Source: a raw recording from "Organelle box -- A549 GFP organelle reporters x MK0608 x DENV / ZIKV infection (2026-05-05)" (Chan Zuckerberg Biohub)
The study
Live human A549 lung adenocarcinoma cells carry one GFP organelle marker and one mCherry virus reporter. Wells combine MK-0608, an inhibitor of viral genome replication, or its solvent DMSO with no infection, dengue virus (DENV) or Zika virus (ZIKV).

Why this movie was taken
It is one of 16 fields of well D3, uninfected with 30 µM MK-0608; uninfected DMSO well D2 was filmed alike. Top left, GFP-G3BP1 (stress granule marker), a maximum projection that may miss part of the cells' depth. Top right, label-free phase, one plane. Bottom left, mCherry pAL40, a DENV infection sensor; from general knowledge, such sensors sit in the endoplasmic reticulum and enter the nucleus once cut by viral protease. Bottom right, merge: GFP green, mCherry magenta. Spinning-disk confocal, 0.353 µm per pixel, four frames at 0, 6, 12 and 18 h after the first; cells can move, divide or detach unseen between them. Fluorescence is reduced in size, gamma 0.7, fixed contrast, and the brightest parts can saturate; bleaching, drift and focus are uncorrected. Fields of one well may overlap and are not independent replicates.

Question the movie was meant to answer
Without virus but with the drug, how do the cells, G3BP1 and the sensor look over 18 h, and does anything change?

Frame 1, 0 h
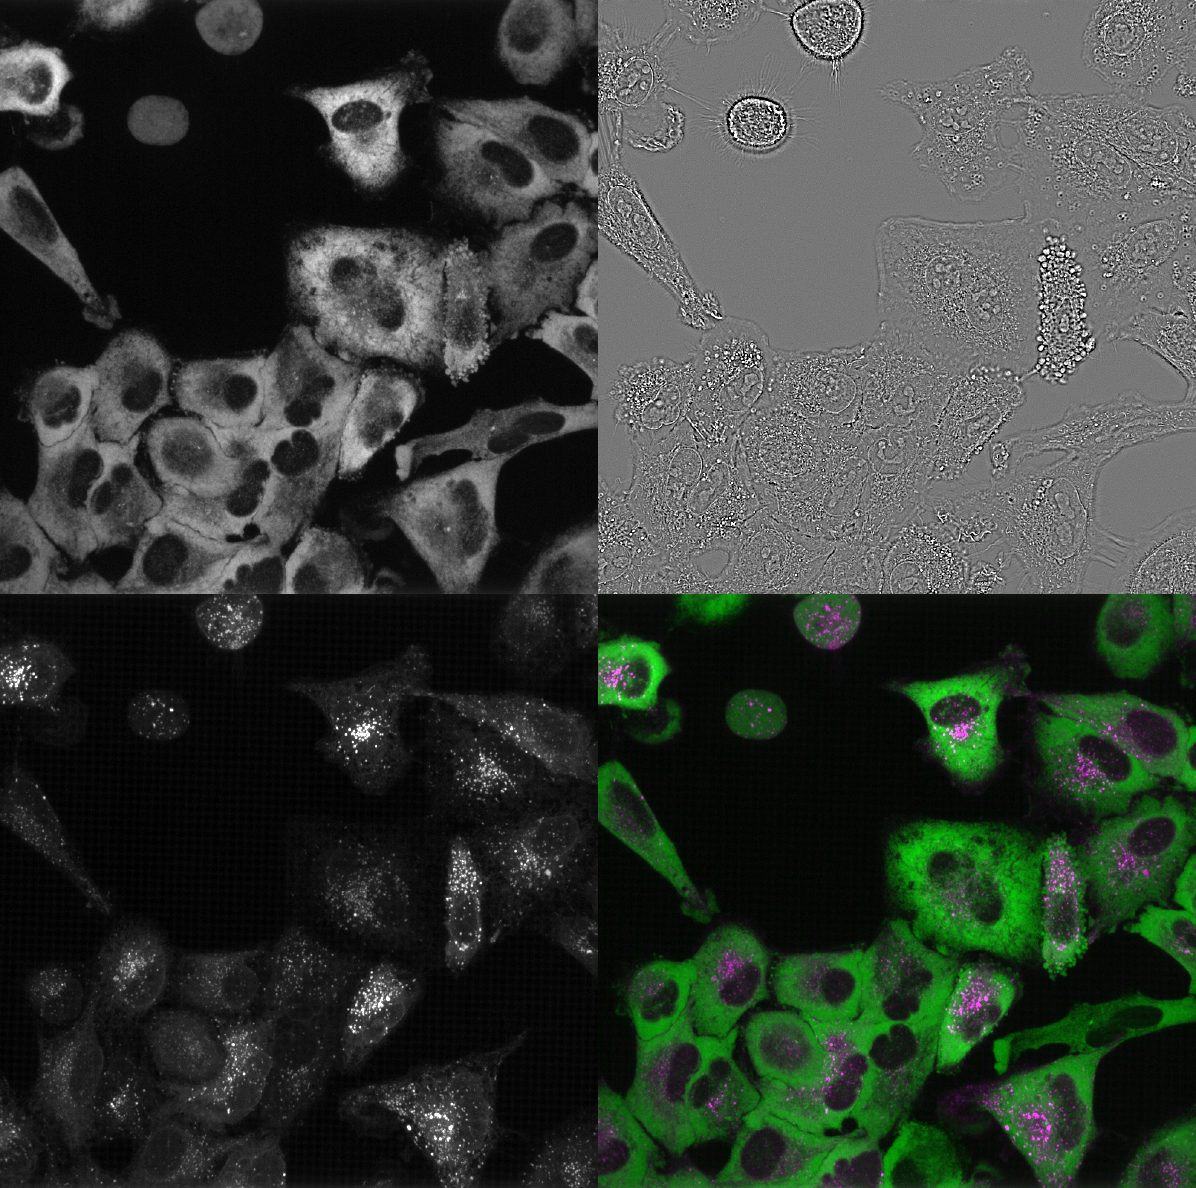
These A549 epithelial cells have no virus to fight, so the frame shows their baseline with MK-0608, a nucleoside analogue whose intended target, the viral polymerase, is absent. The experiment asks whether the drug alone stresses the cells or trips the sensor. G3BP1 is a cytosolic RNA-binding protein. In other work, when translation initiation stalls, it condenses with the released mRNA into stress granules.

Here G3BP1 is still dispersed: it fills the cytoplasm smoothly, leaves nuclei dark and forms no clear granules beyond isolated specks, so there is no sign of widespread translational arrest. The uncut sensor should stay at the ER. Many nuclei are outlined by a thin mCherry rim, as expected for the nuclear envelope, and carry a faint even haze, usually no stronger than the cytoplasm. The haze is probably envelope above and below the nucleus, perhaps with a little free mCherry. Much of the sensor, however, sits in bright puncta beside the nucleus, at levels that vary between cells. These are probably lysosomes or related vesicles, where mCherry keeps fluorescing (PMC3931630), rather than a sign of protease activity.

Most cells are spread, some packed into an epithelial patch and others bordering open substrate; one large cell appears to have two nuclei. Two round cells trailing retraction fibres have G3BP1 throughout, with no nuclear exclusion, as expected in mitosis after nuclear envelope breakdown, though detachment is possible. One narrow cell is covered in blebs, from either injury or contractile rounding.

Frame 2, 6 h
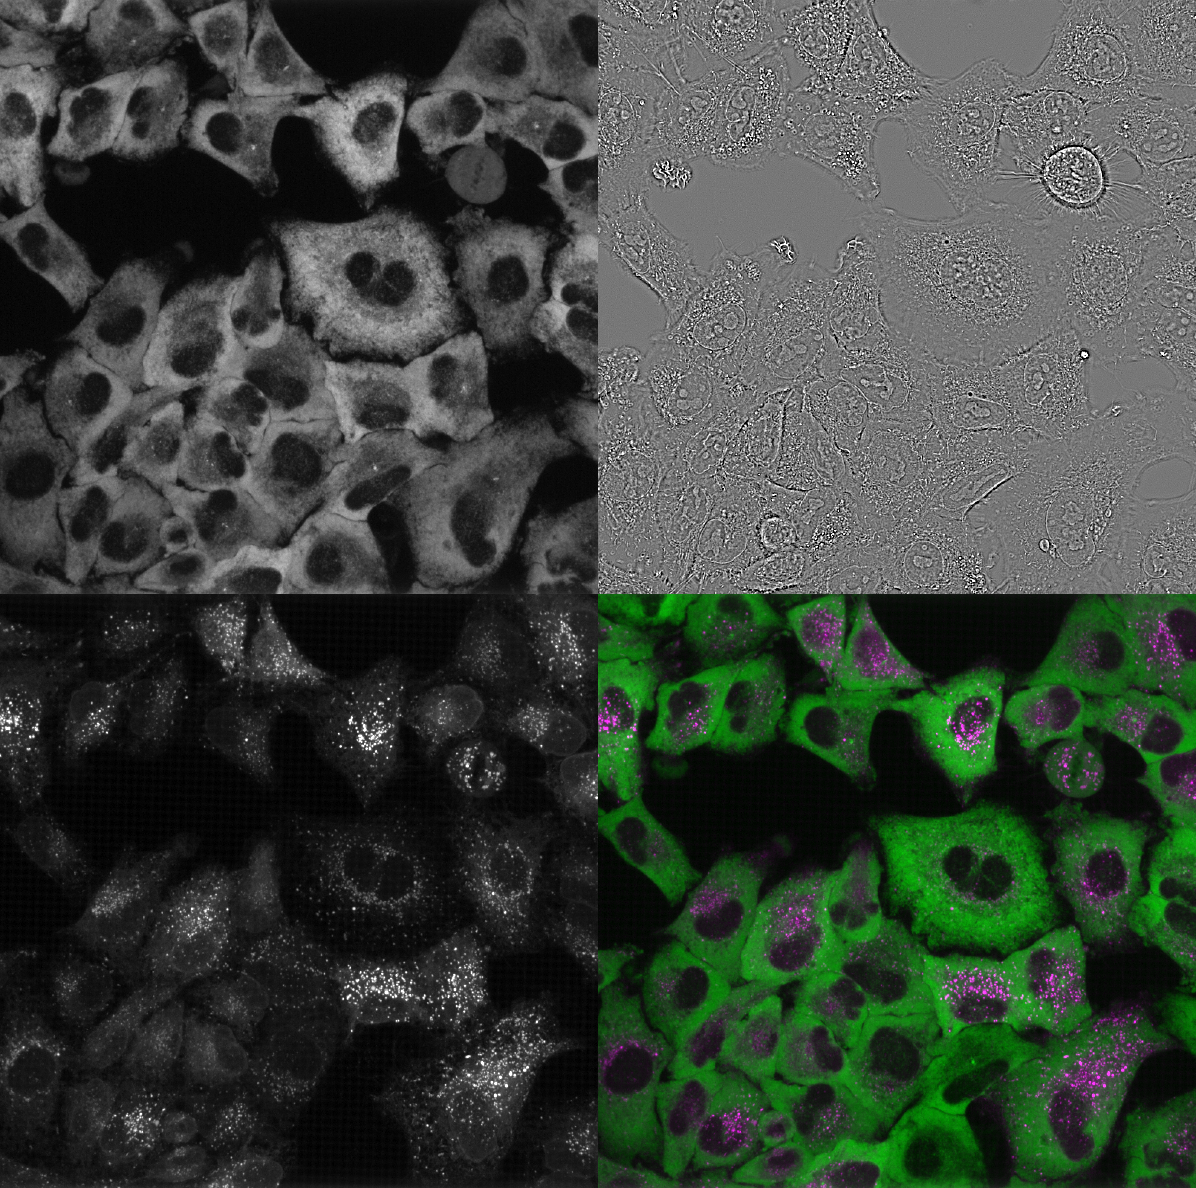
The uninfected cells keep proliferating and spreading under MK-0608, which argues against strong early toxicity. More cells now occupy the field, and they cover about 83% of it, up from 64%, probably by division plus migration. Both rounded cells are gone from their places, where adherent neighbours now lie, some in closely matched pairs. This fits completed mitosis, though the divisions themselves fell between frames. A newly rounded cell on retraction fibres has a central bar that excludes sensor puncta and, more weakly, G3BP1, probably a metaphase plate pushing vesicles aside, so cells are still entering mitosis.

The blebbing cell is no longer recognisable. It may have detached or respread, possibly as one of the two puncta-rich cells nearby, which could equally be daughters of another bright cell.

G3BP1 stays dispersed, with only isolated specks, so there is still no widespread stress-granule response. The sensor remains mainly in cytoplasmic puncta. Some nuclei again show an envelope-like rim and a faint even haze, a little above the dimmest cytoplasm around them but far below the puncta, so none shows the strong nuclear filling expected after cleavage by viral protease. The large cell clearly retains two nuclei, now closely apposed and ringed by puncta.

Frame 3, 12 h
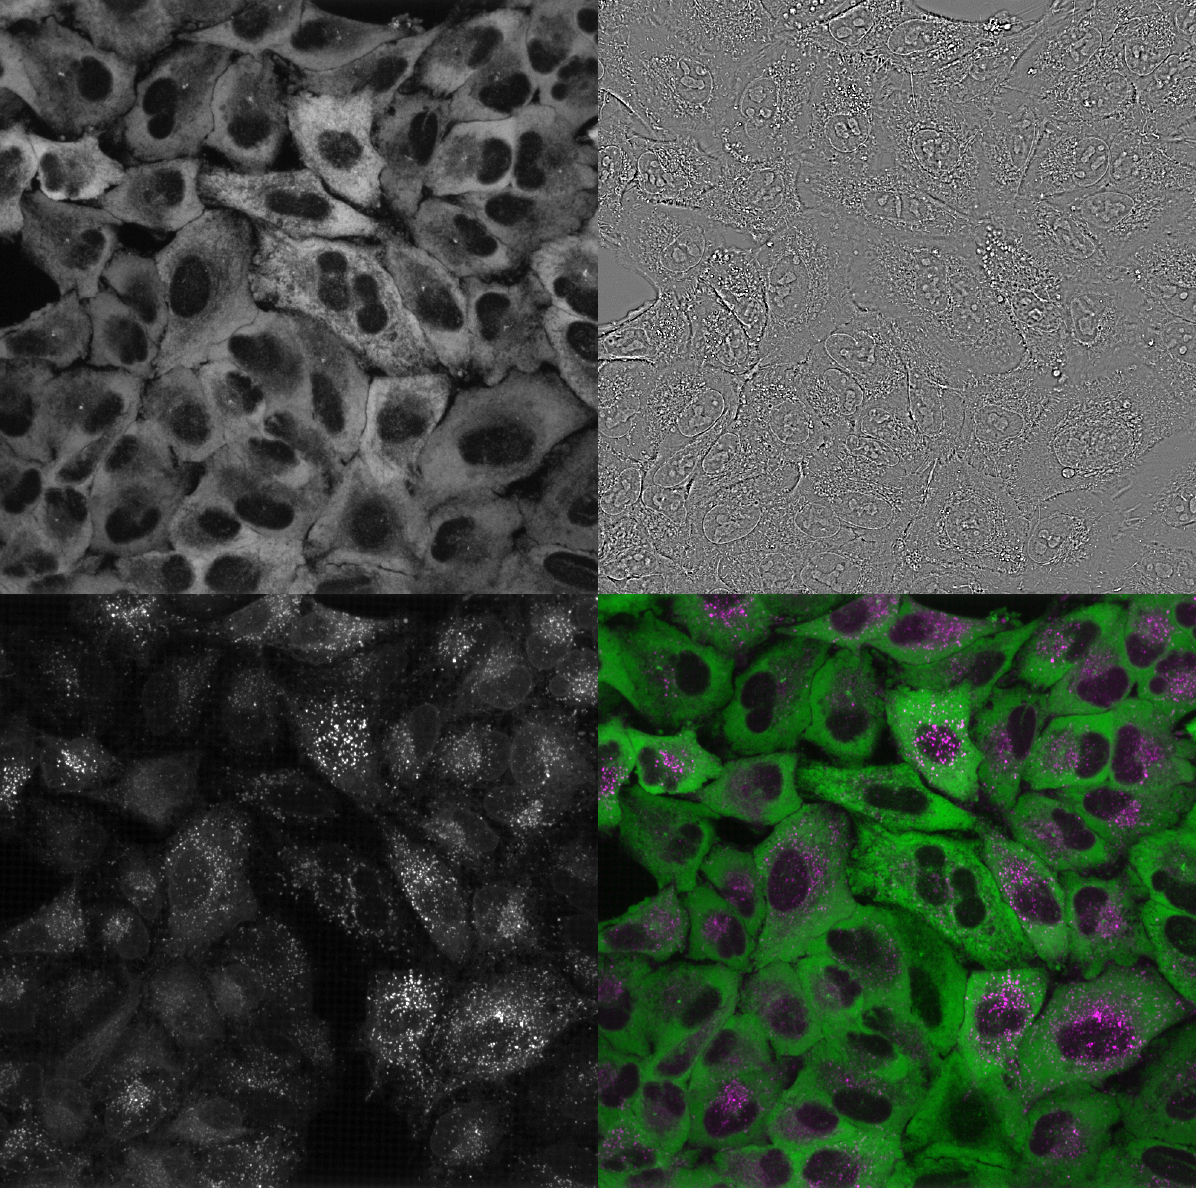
The uninfected cells have closed most of the remaining gaps and now form a nearly confluent epithelial sheet covering about 96% of the field, so growth and spreading continue under MK-0608. Former open substrate is filled by flat, tightly apposed cells. The cell rounded at 6 h is gone from its place, where adherent cells now lie; it probably divided, though that went unseen. No clear mitotic figure is visible now, which could reflect crowding or simply chance in so few cells.

The large binucleate cell is squeezed and elongated between neighbours. It shows four nuclear profiles, either two deeply lobed nuclei or four separate ones after a failed division. Its G3BP1 is mottled by dark gaps, probably vesicles or organelles excluding the protein, rather than condensed into stress granules. Elsewhere G3BP1 remains diffuse, with only isolated specks.

The sensor stays mainly punctate. Puncta overlying some nuclei are probably vesicles above or below them. Many nuclei again carry the thin rim and faint haze, but none fills strongly. One puncta-rich cell has refractile beads along its edge in phase, but the sensor puncta cluster mostly beside its nucleus rather than on the beads, so the beads are more likely surface blebs or other vesicles and do not identify the puncta.

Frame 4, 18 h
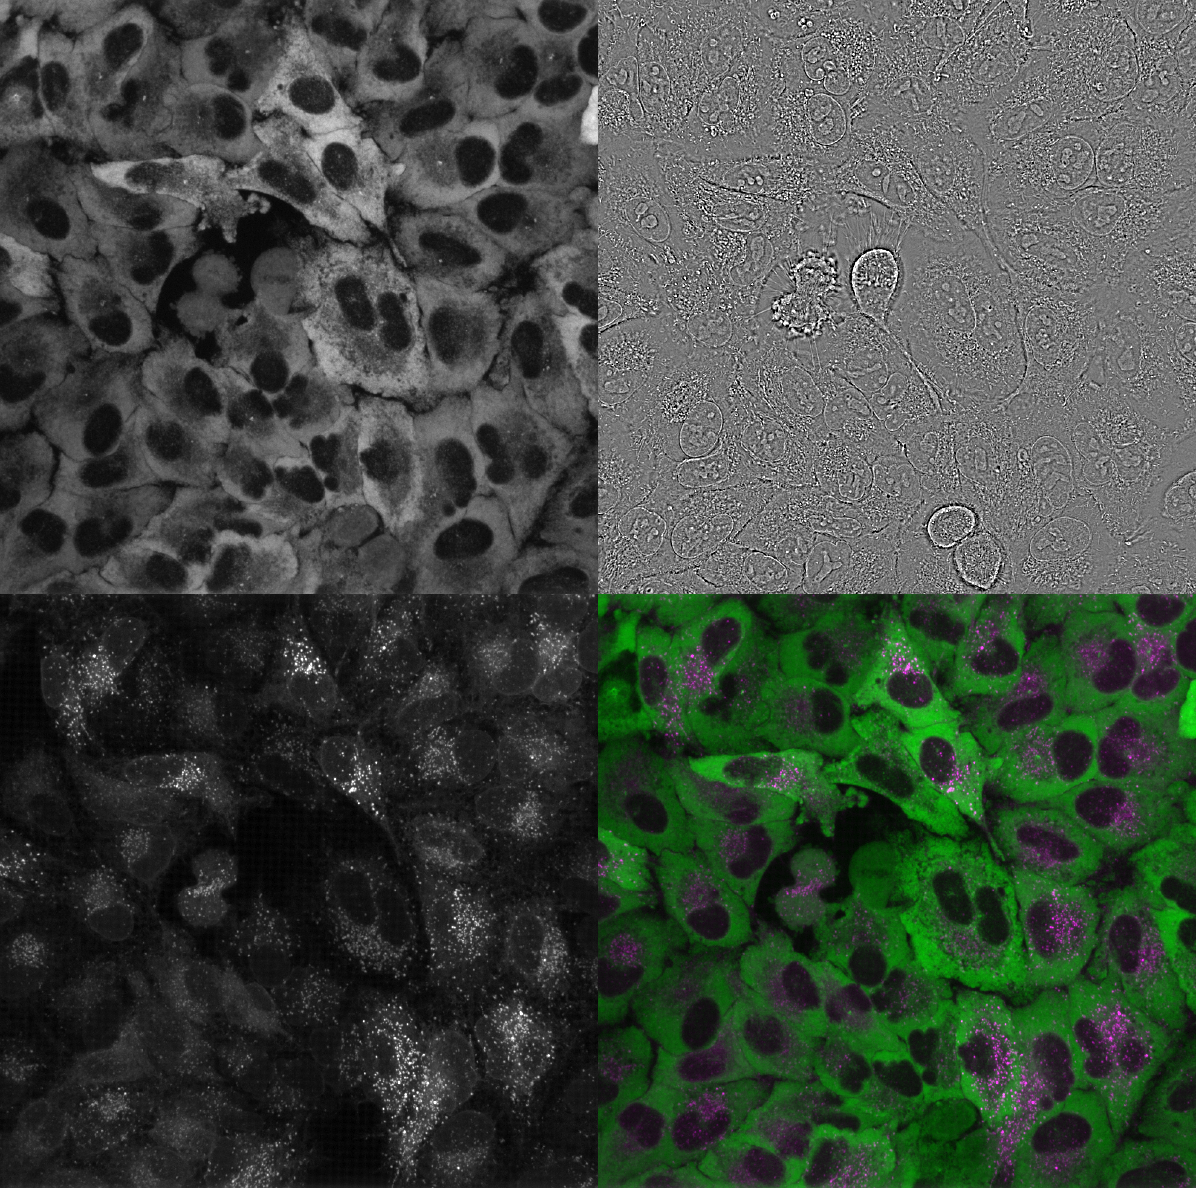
The uninfected cells are still entering division in a crowded sheet after at least 18 h in MK-0608, so the lack of mitotic figures at 12 h was probably chance. A newly rounded, tethered, sensor-poor cell beside the binucleate cell has a bar excluding G3BP1 across its middle, probably a metaphase plate. Its tether reaches back to where a sensor-poor, spread cell lay at 12 h, probably the same cell. Two smooth, touching round cells lie where another sensor-poor cell sat, probably its daughters. A rounded pair blebs heavily, with sensor puncta gathered at its junction, where one spread, sensor-rich cell with a single nucleus lay at 12 h. This fits cytokinesis with cortical blebbing. A similar blebbing pair under DMSO was replaced within 6 h by spread cytoplasm with two nuclei, which makes division likelier than apoptosis without excluding death here. Rounding of these cells probably opened the gap around them, while the older gap at the sheet's edge has filled.

The binucleate cell has spread again and shows two indented nuclei, so the four profiles at 12 h were probably lobes. G3BP1 still forms only isolated specks, and interphase nuclei keep only a faint sensor haze. In this field there is neither a widespread stress-granule response nor sensor activation, and DMSO fields look alike in both.

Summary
The uninfected A549 cells grow, divide and close gaps throughout the 18 h in MK-0608. At 0 h they form a patch bordering open substrate and cover about 64% of the field; they cover 83% at 6 h and about 96% from 12 h. Division plus migration probably explains this. Likely metaphase cells at 6 and 18 h, and a probable daughter pair at 18 h, show that the cell cycle continues, although no division was followed directly. A heavily blebbing pair at 18 h replaces one spread cell and is probably in cytokinesis, though it could be dying; a local gap has opened around it.

G3BP1 stays dispersed in the cytoplasm with isolated specks. In other work it condenses with untranslated mRNA when initiation stalls, so widespread translational arrest is unlikely. In a similar published reporter, the sensor stays at the ER until viral protease releases it to the nucleus (PMC9640912). Here much of the mCherry sits in puncta, probably lysosomes or related vesicles, while many nuclei carry a thin rim and a faint even haze in every frame. None fills strongly.

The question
The movie answers this largely. The main changes are greater crowding and turnover of rounded cells; G3BP1 and sensor distribution stay essentially stable. The 0, 6 and 12 h frames show the sheet closing, 6 and 18 h show mitotic entry, and all four show mostly diffuse G3BP1 and mainly punctate sensor. Three fields of the DMSO well look alike: cells fill in from 46–64% to 86–97% coverage, with sparse G3BP1 specks, punctate sensor, the same faint nuclear haze, and mitotic and multinucleate cells. The haze is therefore background in uninfected cells, not a drug effect. The brightest sensor puncta dim by about a third here and by roughly 10–30% under DMSO, which could be bleaching, focus or dilution by growth. Gross toxicity, widespread stress granules and sensor activation are therefore unlikely. Transient granules between frames, slower growth or occasional death could be missed, and with one well per condition a small drug effect cannot be excluded. Nothing here tests antiviral activity.

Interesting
Several cells carry isolated G3BP1 specks, sometimes beside the nucleus, in all frames. They overlap sensor puncta no more than chance, so they are not sensor bleed-through, and DMSO cells have them too. They could be small condensates, centrosome-associated protein or aggregates. I am fairly sure they exist, but unsure of their identity. Co-staining for TIA1, eIF3 and pericentrin, plus cycloheximide and arsenite treatment, would separate these.

Sensor content differs strongly between neighbours: at 12 h sensor-poor cells lie near puncta-rich ones, and the probable daughters of one, and the probable metaphase cell derived from another, are also poor at 18 h. Expression or vesicular turnover may differ heritably, and poor cells could under-report infection. The variation is clear; the inheritance is tentative. Lineage tracking at minute intervals, reporter mRNA FISH and LAMP1 staining would test this.

One large binucleate cell persists for 18 h without visible division, its nuclei deforming at 12 h and becoming smoother by 18 h. It may be a product of failed cytokinesis or fusion, in arrest. Its persistence is likely, arrest speculative. Multinucleate cells also occur under DMSO, so the drug need not be the cause. DNA content, p21 and EdU measurements would help.

